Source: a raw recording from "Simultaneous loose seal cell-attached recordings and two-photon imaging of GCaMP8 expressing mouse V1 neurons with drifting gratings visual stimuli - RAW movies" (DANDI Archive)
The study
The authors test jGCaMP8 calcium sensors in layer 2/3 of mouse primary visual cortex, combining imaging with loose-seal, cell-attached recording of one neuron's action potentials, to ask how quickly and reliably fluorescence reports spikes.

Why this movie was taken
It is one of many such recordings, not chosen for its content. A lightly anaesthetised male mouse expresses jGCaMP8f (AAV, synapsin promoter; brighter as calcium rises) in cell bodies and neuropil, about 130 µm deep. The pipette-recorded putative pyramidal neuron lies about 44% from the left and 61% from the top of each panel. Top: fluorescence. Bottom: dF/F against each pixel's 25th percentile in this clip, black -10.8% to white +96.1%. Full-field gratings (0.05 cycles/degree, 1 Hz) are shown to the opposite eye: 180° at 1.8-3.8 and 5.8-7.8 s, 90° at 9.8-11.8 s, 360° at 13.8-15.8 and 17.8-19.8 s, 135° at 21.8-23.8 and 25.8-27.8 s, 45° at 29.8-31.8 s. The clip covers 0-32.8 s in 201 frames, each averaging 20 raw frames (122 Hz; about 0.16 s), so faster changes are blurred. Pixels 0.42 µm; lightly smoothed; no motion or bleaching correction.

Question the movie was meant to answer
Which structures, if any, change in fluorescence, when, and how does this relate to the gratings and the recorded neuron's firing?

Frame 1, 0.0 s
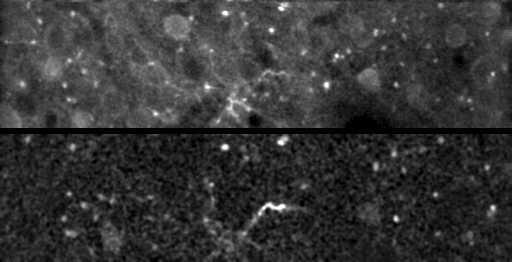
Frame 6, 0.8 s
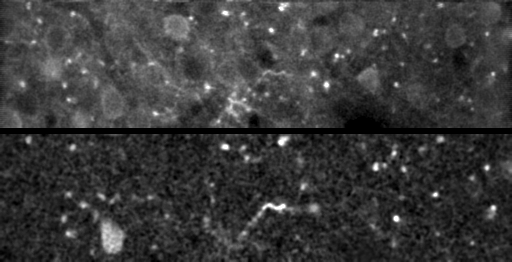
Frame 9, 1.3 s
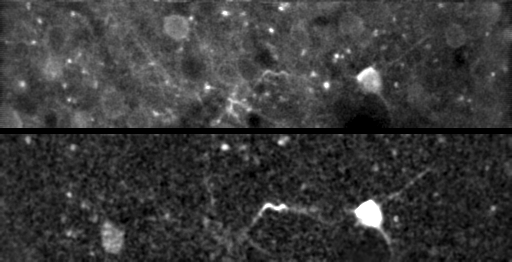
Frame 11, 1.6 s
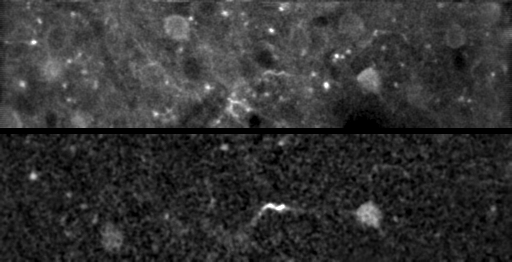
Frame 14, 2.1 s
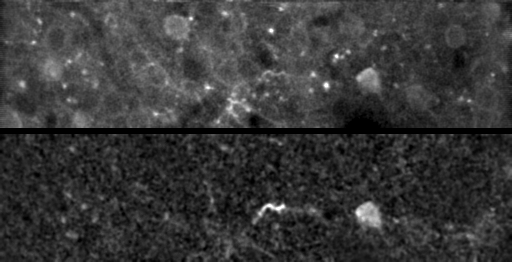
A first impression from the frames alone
The most active neuron puts all its strong bursts into the blank periods, as a stimulus-suppressed cell would. Frames and notes: the soma's strong peaks fall at about 0.7-1.0, 4.4, 5.5, 9.7, 16.4, 17.0 and 20.5 s, all with no grating on, with smaller rises at 13.1 and 13.6 s, also in a blank. The 3.8 s peak falls exactly at grating offset. Inside gratings there are only small rises (2.8-3.0, 6.4, 7.5 s) and the tail of the 9.7 s burst. The notes raise an offset or release effect mainly for 360°, but the pattern covers the first six blanks and three directions, and many bursts come just before the next onset, too late for a fast offset response. Established: suppressed-by-contrast neurons exist in the mouse visual system. Inference: the grating suppresses ongoing firing in this cell, rather than offset triggering it. Against this, gratings fill about half the period, bursts cluster in time so are not independent, and the cell is silent after 20.8 s even in blanks. A roughly 3.5 s intrinsic rhythm beating against the 4 s stimulus cycle (9.7, 13.1, 16.4, 20.5 s) could give the same picture.

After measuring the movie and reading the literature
Most active neuron fires mostly between gratings
In half a minute of mouse visual cortex imaging, one very active nerve cell had eight of its nine strong calcium peaks in the grey pauses between moving stripes and the ninth just as a stripe period ended, but too few pauses were seen to say whether the stripes quieted it or the match was chance.

The test that matters most, the same cell over the rest of its session at full speed, could not be run, and the tests that could be run disagree. I therefore confirm the pattern and leave its cause open.

Seen: one neuron at the left of the field is much more often active than its neighbours while the patched cell is silent. Of its 9 calcium peaks of 20% or more, 8 fall in the grey periods and the ninth straddles the end of a grating. Weaker events do occur in gratings, 11 of 33, and the 9.7 s burst carried on into the 90° grating. Blanks fill 52% of the first 20.8 s and hold 83% of the event mass. Motion, focus, neuropil, saturation and repeated frames do not explain it.

Inferred: that gratings damp the cell. In favour, event mass is higher in the blank in 7 of 8 cycles with one tie (label-swap p 0.008). Activity stays low through the grating and high through the whole blank, which fits damping better than an offset response. A 3.5 s rhythm is not detectable across periods.

Against, mean fluorescence, which needs no event detection, shows the effect in only 5 of 8 cycles (p 0.055-0.15). Shifting the stimulus times by half an averaged frame raises p from 0.016 to about 0.09-0.10, since one large event sits on a grating edge. Averaging 20 raw frames could thus decide the result. Correcting for choice among the six somata with three or more events gives 0.039 one-sided and 0.059 two-sided. After 20.8 s the cell is nearly silent in blanks too. Elsewhere, 7 of about 20 active somata in all six movies have at least 70% of events in blanks, mostly from few events, and 0 of 5 other movies contain one that passes the test. That test has little power.

I put damping and chance at about 42% each, offset response at 8%, rhythm at 5% and artefact at 3%.

The phenomenon, if real, is known. Suppressed-by-contrast cells are a long-described minority, and VIP interneurons are a major source in mouse V1 under almost the same grating (PMC7591255). VIP cells were well driven under urethane (PMC4460767), so this cell's identity cannot be guessed. The source paper, in the passages read, does not analyse unpatched cells of this kind. What is left as new is at most one unidentified example under light anaesthesia. The remaining frames, about 40 grating cycles in this recording (my arithmetic), could settle it.

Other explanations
1. Chance alignment of a bursty cell whose firing wanes, picked after inspection: about 42%. For: the negative results above; the strictly periodic stimulus gives few independent shifts; with about 20 somata over six movies, 0.4 would be expected at p 0.02 (my arithmetic), and 7 of about 20 have 70% or more in blanks. Against: 7 of 8 cycles by event mass, and survival, just, of one-sided selection within this field.
2. Offset or release response: about 8%. For: activity at 3.77-4.43 and 16.07 s follows offsets. Against: first strong activity comes about 0, 1.5, 1.8, 0.3 and 0.7 s after offset, late-blank mass equals early, and the rise at 3.6 s precedes offset.
3. Intrinsic rhythm near 3.5 s beating with the 4 s cycle: about 5%. Vector strength 0.34, p 0.07 alone; p 0.58 over all periods. Not shown, not excluded.
4. Artefact: about 3%. Focus, motion, neuropil and saturation do not explain the peaks. Averaging 20 raw frames and taking a 32.8 s excerpt cannot create the bursts, but averaging blurs which side of a grating edge an event falls on, and the excerpt fixes the number of cycles, so they could create the apparent significance.

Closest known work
Nearest: PMC7591255 (passages opened). Suppressed-by-contrast cells long reported as 1-5% of visual neurons; VIP interneurons a major source in mouse V1, suppressed by high-contrast full-field gratings (0.04 cycles/degree, 1 Hz, 2 s). Same: area, layer, nearly the same stimulus, sign of effect. Differs: calcium imaging with a running/stationary comparison, so awake, 15-24 repeats per condition, identified types, GCaMP6f. It cites de Vries et al. 2020 for suppression below baseline (not opened). What would be left as new is only an unidentified example under light anaesthesia.
PMC4460767 (passages opened): VIP cells in V1 of urethane-anaesthetised mice are robustly driven by sensory input; spontaneous rate 1.3 Hz against 0.74 Hz for putative pyramidal cells. Argues against carrying the awake VIP result over.
PMC5946730 (abstract only): VIP and SST responses depend on stimulus size.

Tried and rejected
Went against suppression: mean dF/F cycle test p 0.055-0.15; half-frame and one-frame timing shifts p 0.08-0.17, 0.3 s shifts 0.055-0.12; two-sided selection correction p 0.059; no effect after 20.8 s; 11 of 33 events in gratings; cycle 2 reversed by mean dF/F.
Rejected as causes: focus loss for the late silence (image similarity 0.94-0.97); neuropil bleed-through (correction at 0.7 leaves the result); the first burst alone (78% without it); a significant rhythm.
Controls: the same pipeline finds grating-driven cells with 0-19% in blanks in several movies. Its power is low: at p 0.025 it detects a five-fold suppression in 18% of simulated runs, so non-significant cells elsewhere do not refute the idea.
Could not be run: same cell in other trials, 122 Hz trace, blank-only control trials, cell typing.

